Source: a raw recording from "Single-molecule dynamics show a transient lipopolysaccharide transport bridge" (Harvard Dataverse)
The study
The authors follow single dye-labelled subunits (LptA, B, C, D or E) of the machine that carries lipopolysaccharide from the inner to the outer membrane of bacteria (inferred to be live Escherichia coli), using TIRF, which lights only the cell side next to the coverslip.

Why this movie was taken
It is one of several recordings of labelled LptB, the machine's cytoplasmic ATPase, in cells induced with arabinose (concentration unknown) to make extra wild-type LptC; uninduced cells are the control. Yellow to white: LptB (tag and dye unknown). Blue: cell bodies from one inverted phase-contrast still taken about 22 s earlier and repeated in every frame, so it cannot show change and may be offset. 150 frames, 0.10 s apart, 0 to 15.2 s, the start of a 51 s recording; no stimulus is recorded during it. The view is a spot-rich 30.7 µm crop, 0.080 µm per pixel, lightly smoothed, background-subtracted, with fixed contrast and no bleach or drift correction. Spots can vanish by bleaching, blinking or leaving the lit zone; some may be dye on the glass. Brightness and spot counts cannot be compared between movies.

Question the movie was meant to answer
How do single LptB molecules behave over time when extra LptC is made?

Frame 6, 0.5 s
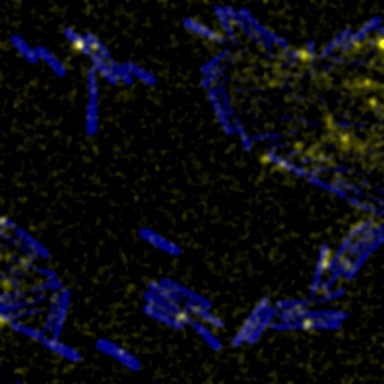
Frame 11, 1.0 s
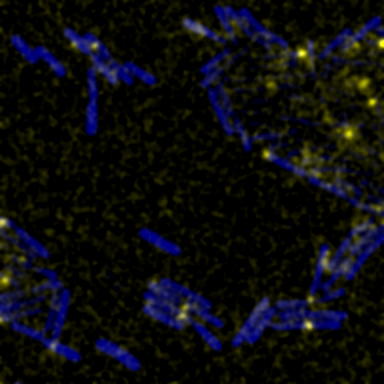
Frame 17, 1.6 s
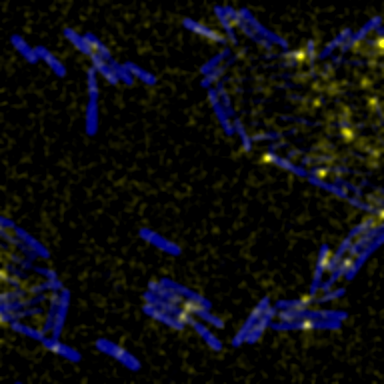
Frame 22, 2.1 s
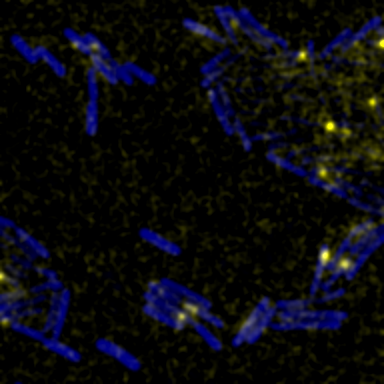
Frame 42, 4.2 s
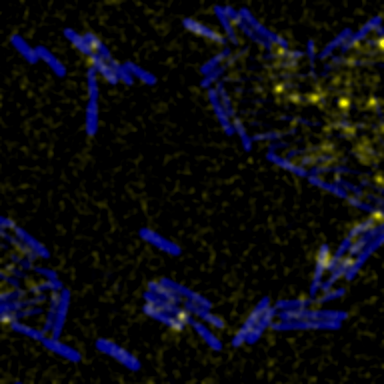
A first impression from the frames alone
One site inside the colony is lit in at least four separate episodes over about 14 s. Frames show a compact LptB spot here at about 0.4-1.2 s, 5.2-6.2 s, 9.1-9.5 s and 12.4-14.7 s, each time within roughly 0.3 µm, with dark gaps of about 3 s or more. Before the second episode, a spot seen at 3.5-4.2 s about 0.6-0.9 µm away appears to shift toward the site. The notes describe the early flicker but do not link it to the later returns. Established: blinking dyes can return to the same place, and some E. coli outer-membrane proteins gather in patches. Inference: either one anchored LptB with long dark states, or a fixed docking place (perhaps a standing LptD/E-LptA assembly) that repeatedly captures different LptB complexes. The second reading would mean that bridges dissolve on the inner-membrane side while the site persists. The approach seen at 3.5-5.2 s mildly favours capture, but the link between those frames is uncertain.

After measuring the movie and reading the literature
One place in a colony lights up repeatedly
A labelled LptB spot is seen four times in 15 seconds in the same small patch of a bacterial colony, but it keeps wandering while lit, so a slow molecule that goes dark and reappears nearby is a likelier explanation than a fixed docking place.

LptB powers lipopolysaccharide export from the inner face of the inner membrane. The first reader saw one place in a colony light up four times in 14 s and proposed an anchored molecule with long dark states, or a standing docking place that captures successive complexes.

What cannot be decided comes first. No fixed-cell, dye-only or two-colour movie is available, so nothing shows whether one molecule returned or several came. The source paper could not be opened.

The four lit periods are real: frames 1-16, 34-62, 86-96 and 119-148, well above nearby background. Dark gaps are about 1.2-2.2 s, shorter than stated, and the 'approaching' spot is linked to the second episode across three dim frames.

In four of four episodes the spot keeps wandering. Its mean-square displacement at 0.5 s is 0.05-0.23 um2 against 0.005 um2 for stuck spots, with localisation error of only 0.02-0.05 um. That argues against an immobile blinking complex and against arrest at a dock.

At this site, brightness is highest near the middle of the cell row and falls to either side (rho -0.52; none along the row). Localisation noise does not reproduce this, but it holds in three of four episodes only and the midline was chosen afterwards. Five of six episode boundaries lie off the midline. A molecule sliding around the curved cell flank out of the TIRF layer would do this; that cause is inferred.

The wider test is weak. Across six movies only 92 of 155 mobile tracks end farther off-axis than their middle, and 91 of 155 end abruptly, as blinking or bleaching would give. A cylinder simulation gives repeated appearances often but four or more only about 1% of the time. Six of 50 immobile spots go dark for a second or more. Frame 37 shows two spots at once. So I commit to 'slow mobile molecule or molecules going dark and reappearing' at about 80%, with edge exit leading and blinking close behind.

Recurrence is ordinary here: it exceeds location nulls in six of six movies, two of them without extra LptC, also without stuck spots. In this colony 6% of equal boxes are lit as often. The spot-rich 15 s excerpt favours such finds.

A persistent capture region is not excluded, since returns stay tight at 6-14 s, but the same data fit cell confinement. Confined envelope proteins on curved cells (PMC5147803) and switching dyes (PMC11301680) are already published. Interest is low.

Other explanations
(1) Blinking of one mobile LptB, about 30% (included in the 80% above). For: 6 of 50 immobile spots go dark for 1 s or more, e.g. (324,262) with gaps up to 14 frames, and 91 of 155 mobile tracks end abruptly. Against: 36 of 50 immobile spots never go dark for 5 frames, though they were selected for long tracks, which biases against blinkers; brightness follows position across the row here.
(2) One anchored LptB with long dark states (first reader), about 3%. Against: MSD at least 10x that of stuck spots in 4 of 4 episodes and the approach of about 0.9 um in episode 2.
(3) Fixed docking site capturing different complexes (first reader), about 5%. For: returns within 0.3 um stay dense at gaps of 6-14 s; a visible approach. Against: motion continues after arrival; the general excess is also in 2 of 2 uninduced movies; molecular identities unknown.
(4) Different molecules confined to a small membrane or polar region, about 10%. For: two spots in frame 37; tight returns to long gaps; a phase gap at x 262-275 might be a pole, but the outline is unreliable.
(5) Noise, drift or splicing: under 2%. Stuck references spread about 0.04 um over the movie and no frames repeat.

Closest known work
Nearest opened: PMC5147803 (passages): single-molecule tracking of TonB and FepA in live E. coli, confined to about 0.27 and 0.18 um radius, with simulation of the curved cell; single steps of bleaching or blinking were used to accept molecules. Same: confined envelope proteins on a curved cell. Differs: other proteins; no recurrence analysis in the passages read. Left as new: only that LptB spots also recur locally, in six movies, cause unresolved.
PMC11301680 (passages): TMR switches repeatedly between bright and dark in live E. coli, JFX650 does not. Same: dye switching can cause repeats. Differs: MutS.
PMC4276291 (passages): TIRF of E. coli membrane protein foci, penetration depth 110 nm, D about 0.14 um2/s. Same: thin lit layer. Differs: multi-GFP clusters.
PMC11898776 (passages) and PMC12498426 (passages): cite the source; no recurring single-molecule sites in passages read.
PMC7536177 (search abstract only): blinking over several seconds causes overcounting and false clusters in PALM.
PMC10842706 (source): not openable.

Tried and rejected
Fixed site or anchored molecule: rejected by MSD against stuck spots. Noise: rejected by control boxes and nulls. Induction-specific recurrence: not supported, same excess in 2 of 2 uninduced movies. Chance overlap as the cause of the overall excess: rejected by location nulls, which cannot separate a returning molecule from a new one. Leaving over the cell edge as a general rule: not supported, 92 of 155 track ends. One-molecule cylinder model: gives four episodes only about 1% of the time. Localisation error as the cause of the brightness-position link: rejected. Hop against second molecule at f36-38: undecided, integrated signal too noisy. Gap-against-distance curve: short returns stay dense at all gaps, so it does not separate the readings. 
Image handling: the sum over depth in TIRF hides which part of the cell wall is seen; smoothing merges spots closer than about 0.25 um; the spot-rich crop and the first 15 of 51 s favour finding recurrences and make rates unrepresentative. Static background subtraction and fixed contrast cannot create appearances and disappearances.

